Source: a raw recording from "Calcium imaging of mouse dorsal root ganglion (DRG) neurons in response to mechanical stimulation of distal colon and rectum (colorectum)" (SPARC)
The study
The authors image DRG neurons in ganglia still connected to the ex vivo colorectum, to characterise colorectal afferents' sensitivity to mechanical and chemical stimuli and locate them in thoracolumbar and lumbosacral DRG.

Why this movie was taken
It is one of many recordings across ganglia, mice and stimuli, not chosen for what it shows. L1 DRG, male mouse, 20.8 weeks, zymosan group. The stimulus, read from the file name, is mucosal shear (fluid flow along the colorectal lining); onset times are not recorded. VGLUT2 sensory neurons express GCaMP6f (brighter when calcium rises); only a small share of a ganglion's neurons serve the colon. Widefield. Top: fluorescence as deposited, reduced in size. Bottom: same field, aligned, each spot's rise over baseline relative to its surroundings (black none, white 4%), lightly smoothed; it hides field-wide changes, and focus shifts, movement or drifting debris can light it up. Rings or crescents there during shifts are probably dust on the optics. 175 frames, 0 to 34.8 s, one in 12 kept, so brief events can be missed. Scale not recorded; the record's pixel size and frame rate do not fit this file.

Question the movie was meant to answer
Do any neurons in this ganglion change calcium during the recording with mucosal shear, and if so which, when and where?

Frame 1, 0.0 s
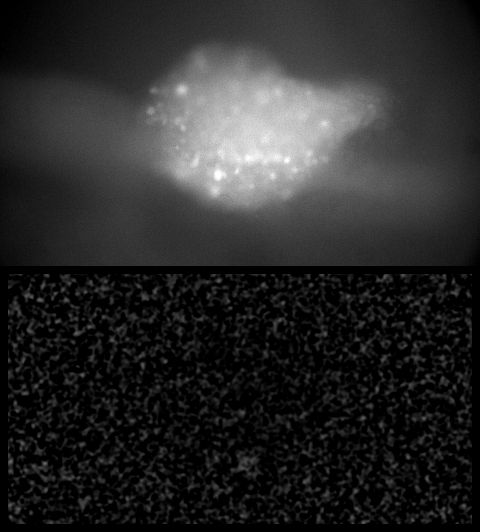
This L1 dorsal root ganglion holds the cell bodies of sensory neurons, still wired through their peripheral axons to the isolated colorectum. Fluid sheared along the lining should deform mucosal endings; if mechanically gated channels depolarise them enough, spikes travel up the axon and can invade the soma, where voltage-gated calcium channels open and GCaMP6f brightens. A responding afferent should therefore show as one soma-sized spot rising quickly and fading as calcium is cleared. Only a few neurons here serve the colon, so most should ignore the stimulus. Zymosan, a yeast-wall irritant, heightens responses to colorectal distension in mice in other studies [PMC6288476]; this movie alone cannot test that.

Most neurons now appear to be at rest. Bright somata stand out along one flank of the ganglion and around its ends, over a haze from out-of-focus cells, while the attached nerve is dim. That brightness reflects indicator level, depth and resting calcium, and does not identify active cells. The rise-over-baseline map shows mainly noise, with one faint patch near the outer margin of the flank with the brightest somata. It is broader and more diffuse than an in-focus cell body, as a neuron lying out of focus would be if its calcium were already raised; slight movement could look similar, and one frame cannot separate them. Whether flow has begun is unknown.

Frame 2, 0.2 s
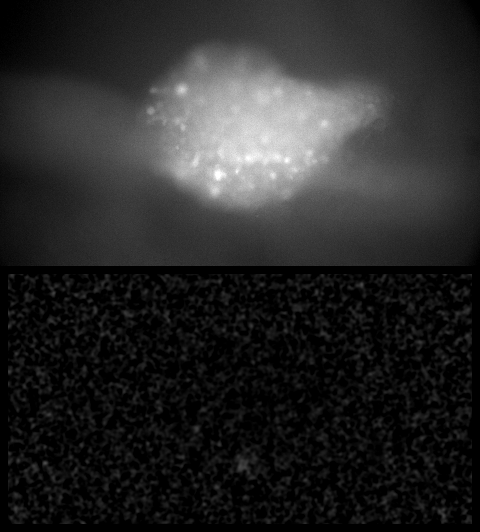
No neuron visibly switches on over these 0.2 s. The bright somata keep their positions and brightness, and elsewhere the rise-over-baseline map is a reshuffled, somewhat weaker speckle, as expected of noise rather than firing.

The faint patch near the outer margin of the flank with the brightest somata is the exception. It stays in the same place while the speckle around it changes, and the tissue does not shift between the two frames, so the site is probably slightly above its baseline rather than showing chance noise or movement. A neuron lying below the focal plane would look broad and soft-edged in widefield, and GCaMP6f left bright by spikes before the recording began would linger through such a short interval. If so, the patch should fade smoothly over the next second or so unless the cell keeps firing, whereas a focus offset should change together with the neighbouring somata. Neither reading ties it to shear yet.

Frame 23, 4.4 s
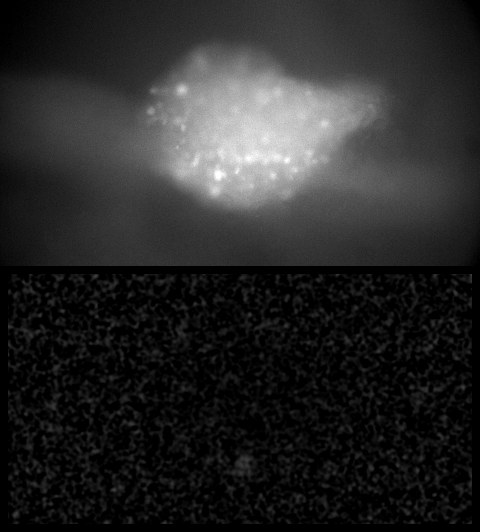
One neuron near the outer margin of the flank with the brightest somata is probably taking up calcium in a slow, weak bout that was already under way when the recording began. Its patch climbs from the first frames, gathering into a compact, round spot with crests near 2.4 and 3.4 s, about 2% above its surroundings, then falls to roughly half by 4.4 s. The smooth fade expected from earlier spikes alone did not happen, so leftover calcium cannot explain it.

A rise that builds over three seconds is more consistent with repeated spikes, each adding calcium before the last is cleared, than with a single spike; in other DRG recordings GCaMP6f resolves single spikes up to about 4 per second and sums faster ones [PMC6513768]. The ganglion holds still while the spot grows, and neighbouring somata do not brighten with it, so movement does not explain the rise. A small tissue shift begins only at about 4.2 s, after the fall has started. The spot is nearly twice as wide as an in-focus soma, so the cell probably lies below focus, which would dilute its signal. Spontaneous firing and shear-driven firing remain equally possible.

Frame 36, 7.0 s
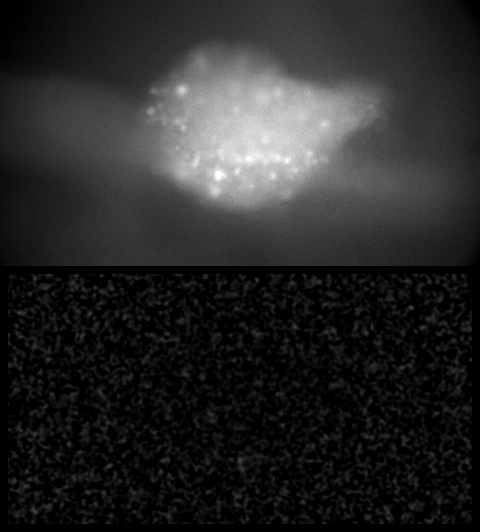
The same probable neuron seems to take up a second small load of calcium and then clear only part of it. Its spot near the outer margin of the bright-soma flank is lowest at about 4.8 s, strengthens to a crest at 5.4 s, falls steeply by 6.2 s, and then holds at roughly a third of its earlier peak through 7.0 s.

This suggests that brief, weak firing renewed the calcium signal before the cell slowed, and that either sparse spikes or slow late clearance keep calcium a little raised afterwards. A steep fall over 0.6-0.8 s is not too fast for GCaMP6f in a DRG soma, where other work separates single spikes several times a second [PMC6513768]. The dip and crest do overlap a small shift of the whole ganglion between about 4.2 and 5.2 s, so part of this second rise may be movement, although neighbouring somata do not change with it. No other neuron responds clearly, and without onset times the two rises cannot be tied to shear.

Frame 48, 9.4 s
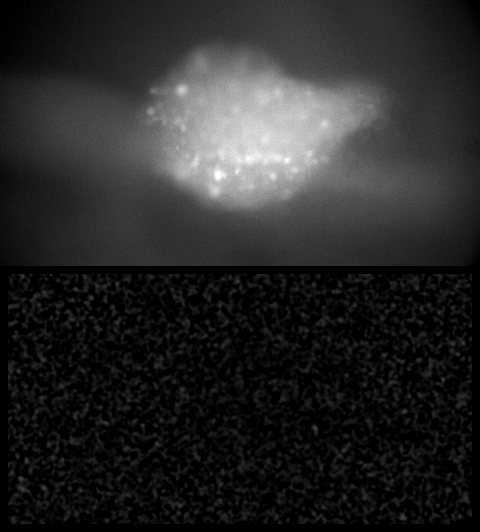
The first candidate neuron finishes clearing its calcium over these 2.4 s. Its site near the outer margin of the bright-soma flank stays faintly raised until about 8.4 s, then sinks towards the speckle by 9.4 s, without a convincing third rise. Whatever drove its two earlier rises has therefore slowed or paused, and a faint tail of over 2 s points to a few late spikes or slow late clearance.

A second, smaller spot now stands slightly above the speckle at the far end of the bright-soma row, toward the tapered end of the ganglion, among small in-focus somata. It has been creeping up for several seconds instead of appearing at once, and it is only about half as wide as the outer margin candidate would suggest for a cell in focus. A small neuron there may be taking up a little calcium, but a bright edge displaced by slow tissue drift would look the same. Spikes should produce steps or a clear climb over the next second. No other cell responds, and nothing yet points to a shared shear response.

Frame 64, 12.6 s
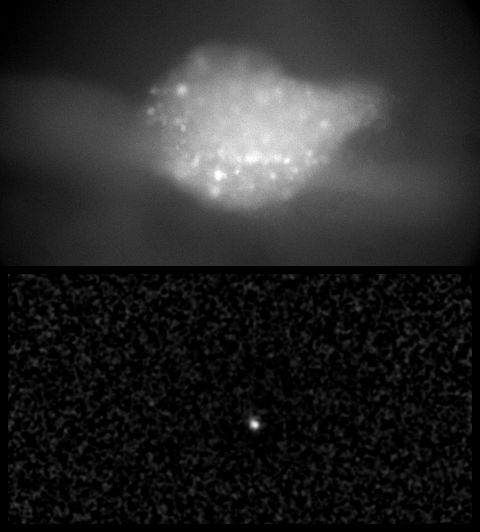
One neuron in the middle of the bright-soma row is now loading calcium, the clearest response so far. It is at baseline through 11.8 s and then jumps by nearly 3% over its immediate surroundings within a single 0.2 s step at 12.0 s, climbing further to a compact, soma-sized spot near the top of the 4% scale by 12.6 s. The abrupt first step is what one or a few spikes would give; GCaMP6f usually peaks within a fraction of a second of a spike, so the continued climb suggests that a train follows, with entry outpacing clearance. Slow diffusion of calcium inward from the membrane of a large soma could also contribute. Equally bright neighbours in the row stay quiet and the tissue does not move, which argues against movement or focus.

The narrow spot suspected at 9.4 s, farther along the row, does not grow; it lingers dimly just above the speckle, narrower than a soma, which suits a slightly displaced bright edge better than firing. The first candidate also stays silent. With only one cell active, shear-driven and spontaneous firing remain possible; slow clearance should now follow.

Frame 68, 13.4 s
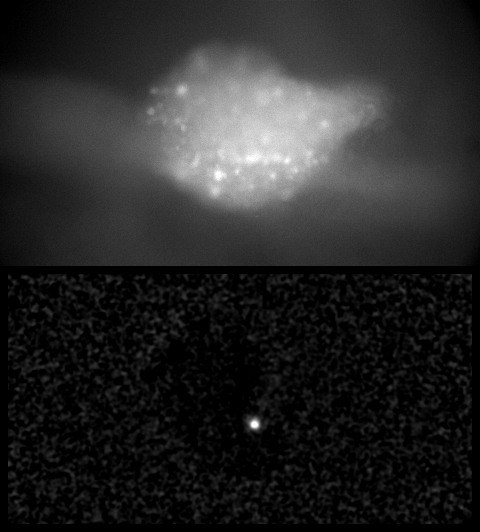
The neuron in the middle of the bright-soma row is still gaining calcium, so the clearance I expected after 12.6 s has not begun. Its spot stays in place, turns rounder and stronger through 13.0 s, and holds at the top of the 4% scale through 13.4 s; against its immediate surroundings the soma itself is then about 6% brighter than at rest. About 1.4 s after its abrupt start, one spike is an unlikely cause. Continued firing probably keeps voltage-gated entry ahead of pumps and mitochondria; release from the endoplasmic reticulum could prolong the signal. The faint surrounding halo is most simply its light scattered in tissue, not neighbours joining.

No other neuron switches on. At 13.4 s a round shadow suddenly dims much of the ganglion's interior by about 3% without any shift of the tissue, so it is probably an out-of-focus particle passing through the light path and not a change in the cells. It follows the neuron's rise and cannot explain it. One afferent firing alone fits sparse colonic innervation, yet does not establish shear as the cause.

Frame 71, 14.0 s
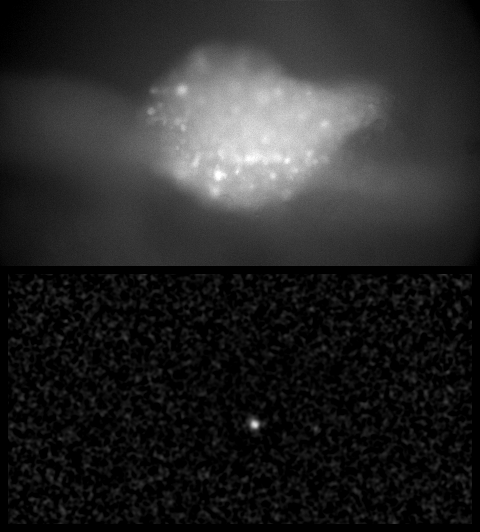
The neuron in the middle of the bright-soma row loses over a third of its calcium signal. Against its immediate surroundings it falls from about 6% at 13.4 s to about 4% at 13.8-14.0 s, when it is still far above the speckle. Firing has therefore probably slowed or paused, letting membrane pumps, sodium-calcium exchange and mitochondria outpace entry. A loss this partial fits a soma handling a sizeable load, and a few late spikes could be holding it up.

The round shadow moves to the outer margin at 13.6 s and is gone by 13.8 s, as a drifting particle would, while the cell stays raised in the same place. The low values at 13.8 and 14.0 s come after the shadow has passed, and equally bright somata in the row do not dip, so the fall belongs to the cell. No other neuron joins in, so a common shear-evoked volley is not seen.

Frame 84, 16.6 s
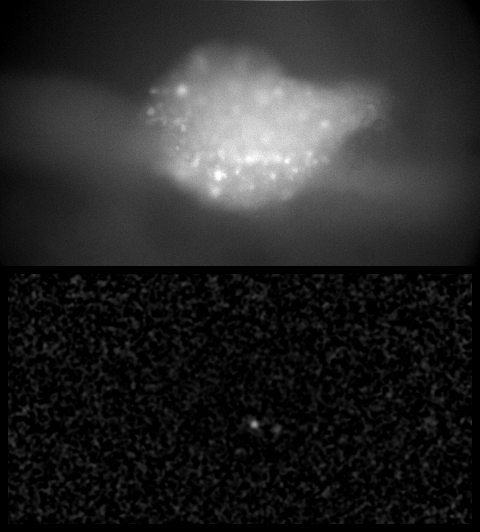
The neuron in the middle of the bright-soma row is clearing calcium in an uneven way, so its firing probably did not stop cleanly. Its spot regains strength at 14.2-14.4 s, falls to a clear low at about 15.4 s, recovers by 15.8 s, then weakens to about half the map's range at 16.6 s. Clearance alone gives a smooth decline, so each recovery suggests a few further spikes reloading the soma. Movement or focus is an unlikely cause, because the tissue holds steady and equally bright somata in the row do not dip and recover with it. More than 4 s of raised calcium still favours repeated firing over one spike.

A fainter, soma-sized patch builds beside this cell, toward the tapered end, from about 16.2 s to 16.6 s. A neighbour is probably beginning to load calcium: it grows from frame to frame and no tissue shift occurs then. A weak crescent nearer the outer margin and a faint patch beyond the ganglion appear at 16.6 s too, so some caution remains. A responding neuron should persist or grow once those fade. Shear remains untested as the cause.

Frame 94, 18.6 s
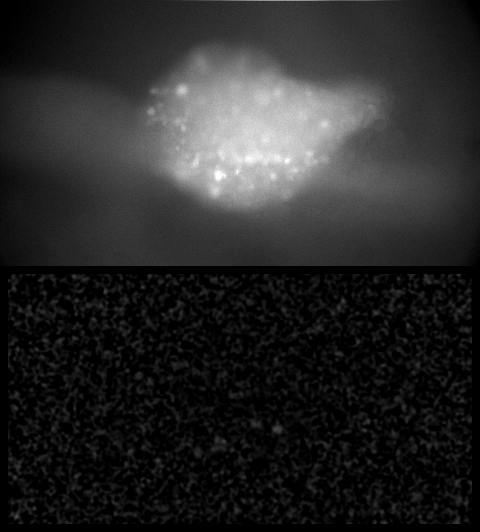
The neuron in the middle of the bright-soma row is now clearing most of its calcium without clear further reloading. Its spot fades from 16.6 s and is barely above the speckle by 18.2-18.6 s. A decline over about 1.5 s fits extrusion and buffering after firing has stopped, and ends a bout of roughly 6 s.

Its neighbour toward the tapered end has probably taken up a smaller calcium load, about 2% over its surroundings. That spot strengthens to 17.4 s, dips briefly at about 17.8 s, and is raised again at 18.6 s, outlasting the crescent and the patch beyond the ganglion that appeared near its start. This persistence supports calcium in the cell over any passing disturbance. The neighbour stays raised as the first cell fades, so it is not merely scattered light from it; weak, repeated firing is plausible. The staggered timing could reflect different thresholds or receptive fields under shear, or unrelated spontaneous firing.

Faint patches around the brightest soma at 18.6 s are too new to separate from a slight shift.

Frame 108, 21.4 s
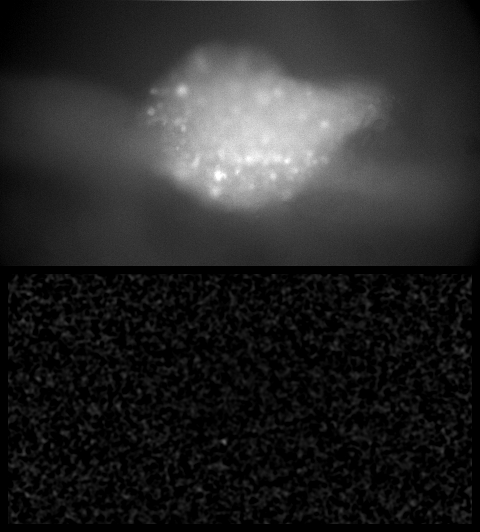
The neuron in the middle of the bright-soma row takes up calcium again, in a briefer and weaker bout. It is near baseline through 19.6 s, jumps to about 3% over its surroundings within one 0.2 s step at 19.8 s, has lost half of that by 20.2 s, and is back near the speckle by about 21.2 s. The long bout had ended, but the cell was not finished firing. Such an abrupt rise and quick fall fits one or a few spikes, whereas the earlier 6 s signal needed sustained firing.

The neighbour toward the tapered end clears over the same period, more slowly: it weakens from about 19.2 s, is still faintly raised at 20.0 s and reaches the speckle by about 21.2 s. Its decline began before the mid-row cell rose and ran smoothly through that rise, which argues against a shared focus shift and for separate drives.

A narrow spot at the edge of the brightest soma, which has been strengthening slowly since about 17 s, persists to 21.4 s. It is about half the width of an in-focus soma and lacks steps, so slow tissue drift shifting a bright edge is more likely than a small adjoining neuron firing. Nothing here ties any cell to shear.

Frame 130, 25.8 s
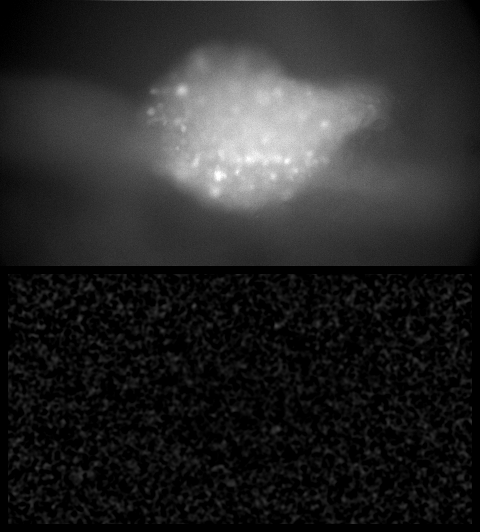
The neighbour toward the tapered end starts taking up small calcium loads again while the other candidates are quiet. After reaching the speckle at about 21.2 s its site brightens weakly near 22.2, 23.2 and 24.2 s, sinking back between, and is raised again from about 25.4 s through 25.8 s. Each rise is only about 1% over its surroundings, so single ones are close to noise, but they return to the same soma-sized site with gaps near a second. Sparse spikes, each largely cleared before the next, would look like this.

The cell in the middle of the bright-soma row shows at most a slight rise at 21.8 s and no third bout, so whatever drove its long and short bouts has paused. The first candidate near the outer margin is silent too.

The narrow spot at the edge of the brightest soma fades gradually over the whole interval and is only just above the speckle by 25.8 s. So slow a decline suits a slightly displaced edge settling back better than a neuron clearing calcium.

A weak crescent near the outer margin accompanies the neighbour at 25.8 s, as at 16.6 s, but the tissue does not shift then. Nothing marks a shear onset.

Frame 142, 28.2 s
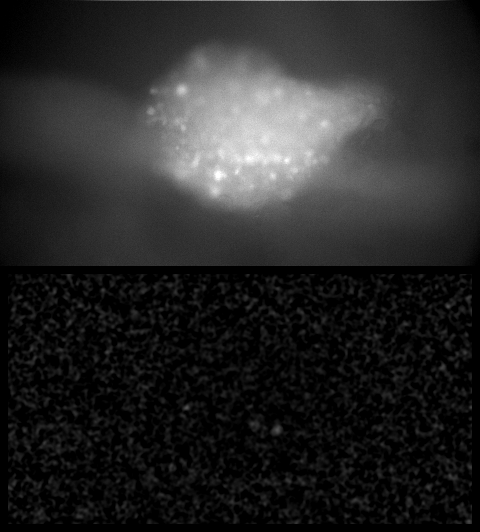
The neighbour toward the tapered end is loading more calcium. Its spot stays dim through 26.6 s, is strong at 27.0-27.4 s, weaker at 27.6-27.8 s, and strong and soma-sized again at 28.0-28.2 s, while the crescent seen beside it at 25.8 s is gone. The ganglion does jump slightly between 26.2 and 26.4 s, but the spot was raised before that jump and its two crests come after it, so movement is a poor explanation. Two crests about a second apart suggest spaced spikes, the second load arriving before the first is cleared. This also makes the cell's earlier response more credible.

At 28.2 s a fainter, broader patch appears at or near the site of the mid-row neuron. It may be starting a third bout, but one frame cannot establish that.

A narrow spot among the small somata at the end opposite the taper holds its place from about 27.0 s and slowly strengthens. A small neuron there may be firing weakly, though a slight shift of a bright edge remains possible. Overlapping activity could reflect shared colonic drive, but nothing dates it to shear.

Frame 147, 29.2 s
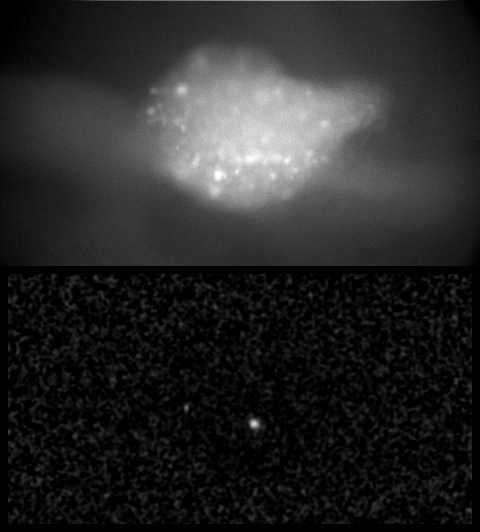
The mid-row neuron is loading calcium in a third bout, so the faint patch at its site at 28.2 s was a real start. Its spot tightens and strengthens at almost every step, becoming compact and near the top of the 4% scale by 29.2 s. A climb lasting about a second again suggests a train of spikes outpacing clearance, as at 12-13 s. Three bouts separated by quiet gaps show intermittent drive, though not whether it comes from shear or arises spontaneously.

The neighbour toward the tapered end clears meanwhile. Its spot is weaker at 28.4 s, barely visible at 28.6 s and close to the speckle by 28.8-29.0 s, but compared with a wider surround the cell declines more slowly and is still slightly raised at 29.2 s; the brightening cell nearby exaggerates its fall on the map. The opposite changes again argue against a shared focus shift.

The narrow spot at the end opposite the taper persists, now slightly elongated, without clearly growing; weak firing and a shifted bright edge both remain possible.

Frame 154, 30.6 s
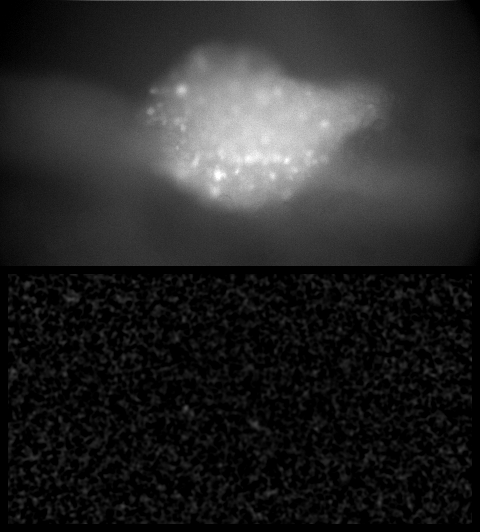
The mid-row neuron has stopped its third bout and is clearing calcium. Its spot is still strong at 29.4 s, then weakens at almost every step, to roughly half by 30.0 s, and is barely above the speckle at 30.6 s. This smooth fall over little more than a second, without the reloading seen at 14-16 s, suggests that firing ended cleanly and that pumps, exchange and buffers then worked unopposed. With a bout of only about 2.4 s, the cell probably fired fewer spikes than in its first bout of roughly 6 s.

The neighbour toward the tapered end does not clearly return as this cell dims, so its calcium has probably cleared. A faint tail from the mid-row spot in that direction at 30.6 s is too close to noise to count as a new rise.

The narrow spot at the end opposite the taper fades by 30.0 s and is faintly back at 30.6 s, which still does not separate weak firing from a shifted edge. No onset time links this bout to shear.

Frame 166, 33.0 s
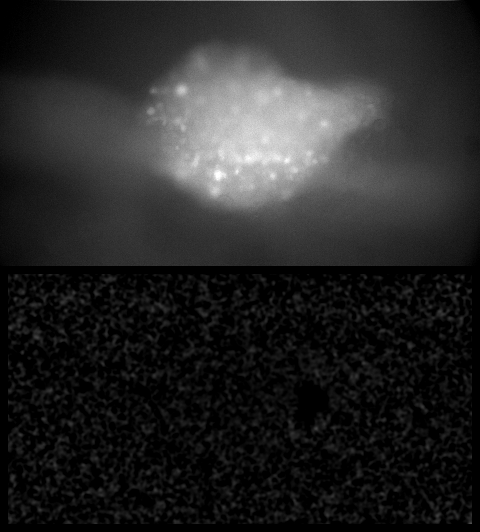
The mid-row neuron finishes clearing the calcium from its third bout and then stays quiet. A faint trace remains at its site at 31.0 s, sinks into the speckle by about 31.4-31.8 s, and does not return by 33.0 s. With no reloading, extrusion and buffering have probably brought it back near rest, so its drive has paused again. The neighbour toward the tapered end stays silent, and the narrow spot at the end opposite the taper is lost too, leaving its origin undecided.

A dark patch enters near the base of the taper by 32.2 s and travels through the ganglion's interior toward the bright-soma row by 33.0 s. Neurons do not move like this, so it is most likely debris drifting in the bath and blocking light rather than a wave of falling calcium. The weak bright spots along its leading edge at 33.0 s may come from light bent around it, and cannot yet be counted as neurons firing.

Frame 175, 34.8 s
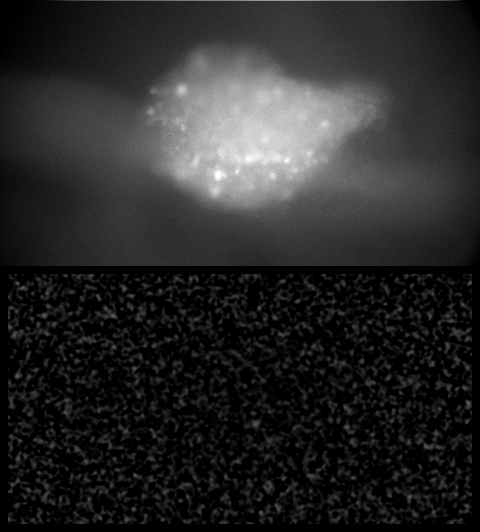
The mid-row neuron probably takes up one more small calcium load as the recording ends. It is near baseline through 34.2 s, steps up by about 1.5-2% over its surroundings at 34.4 s and declines to 34.8 s, when stronger speckle everywhere blurs its spot. One or a few spikes would suffice, as in the short bout near 20 s, but this rise is too brief to be as secure as the three before it.

The dark patch keeps travelling past the bright-soma row to the outer margin and fades there by about 34.2 s, supporting drifting debris. The bright spots at its edge do not stay put, so they were not neurons firing. The mid-row spot lies away from its path.

Overall, one neuron fires in repeated bouts, its neighbour toward the tapered end probably fires in smaller ones, a deeper cell near the outer margin was probably active at the start, and most cells stay quiet. That suits sparse colonic innervation, but without onset times shear cannot be separated from spontaneous activity.

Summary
This L1 ganglion holds the somata of sensory neurons still wired to the colorectum. Spikes reaching a soma open calcium channels and brighten GCaMP6f; pumps, exchange and mitochondria then restore rest. Most neurons showed no visible change. The clearest active cell, in the middle of the bright-soma row, jumped up within 0.2 s at 12.0 s, peaked about 6% above its surroundings at 13.2-13.4 s, crested again at 14.2 and 15.8 s, and cleared by about 19 s. It rose briefly again at 19.8-21 s, more strongly from 28.2 s with a tail to about 31.5 s, and probably at 34.4 s. Long, uneven rises suggest repeated spikes; shorter ones need only a few. Its neighbour toward the tapered end probably loaded smaller amounts from about 16.2 to 21 s, weakly and repeatedly from 22 s, and again at 27-29 s. A broad, dim site near the outer margin, already raised at the start, crested at 3.4 and 5.4 s and faded by about 10 s; it is probably a deep neuron. A round shadow at 13.4-13.6 s and a dark patch at 32.2-34.2 s were most likely drifting particles.

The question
Partly answered. At least one neuron changes calcium: the mid-row cell, at about 12-19, 19.8-21 and 28.2-31.5 s, with a less secure rise at 34.4 s. The frames at 12.6-13.4, 15.8 and 29.2 s show it best. The neighbour toward the tapered end probably responds at 16.2-21 and 22-29 s; the 17.4 and 27.2 s frames are strongest. The outer-margin cell is probable at 0-10 s; narrow spots at bright edges are undecided. The movie cannot show that shear caused any of this, because onset times are missing. Other recordings of this ganglion weaken the link: the same three sites also brighten in two recordings labelled as probable distension and in a second shear recording, with bouts at different times. Ongoing firing, or afferents sensitive to both stimuli, would explain this; purely mucosal afferents are usually silent at rest and answer with a brief burst [PMC6288476]. Quiet cells may have fired too briefly or too deep to detect.

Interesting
1. The mid-row neuron fires in separated bouts of unequal size. This could reflect repeated flow pulses, colonic contractions, or intrinsic bursting, perhaps promoted by zymosan. I am confident of the bouts, not their cause; their different timing in the other recordings leans towards ongoing activity. Log flow and colonic movement, compare no-flow periods and untreated mice, then block conduction in the attached nerve.

2. The two adjacent cells change in opposite directions near 20 and 29 s. Separate receptive fields or thresholds could explain this, but chance is the simpler reading: in another recording of the same ganglion they peak together, and the map's local subtraction exaggerates the contrast. Confidence is low. Measure each soma's raw trace over repeated trials, and probe the lining point by point.

3. The mid-row cell's first bout dips at about 14.0 and 15.4 s and recovers by 14.2 and 15.8 s. Renewed spiking is likely, and calcium release from internal stores could contribute; focus change is unlikely, because neighbouring somata stay level. Confidence is moderate that the dips belong to the cell, low on mechanism. Record spikes during full-rate imaging with a calcium-insensitive reference dye, then repeat with stores depleted.

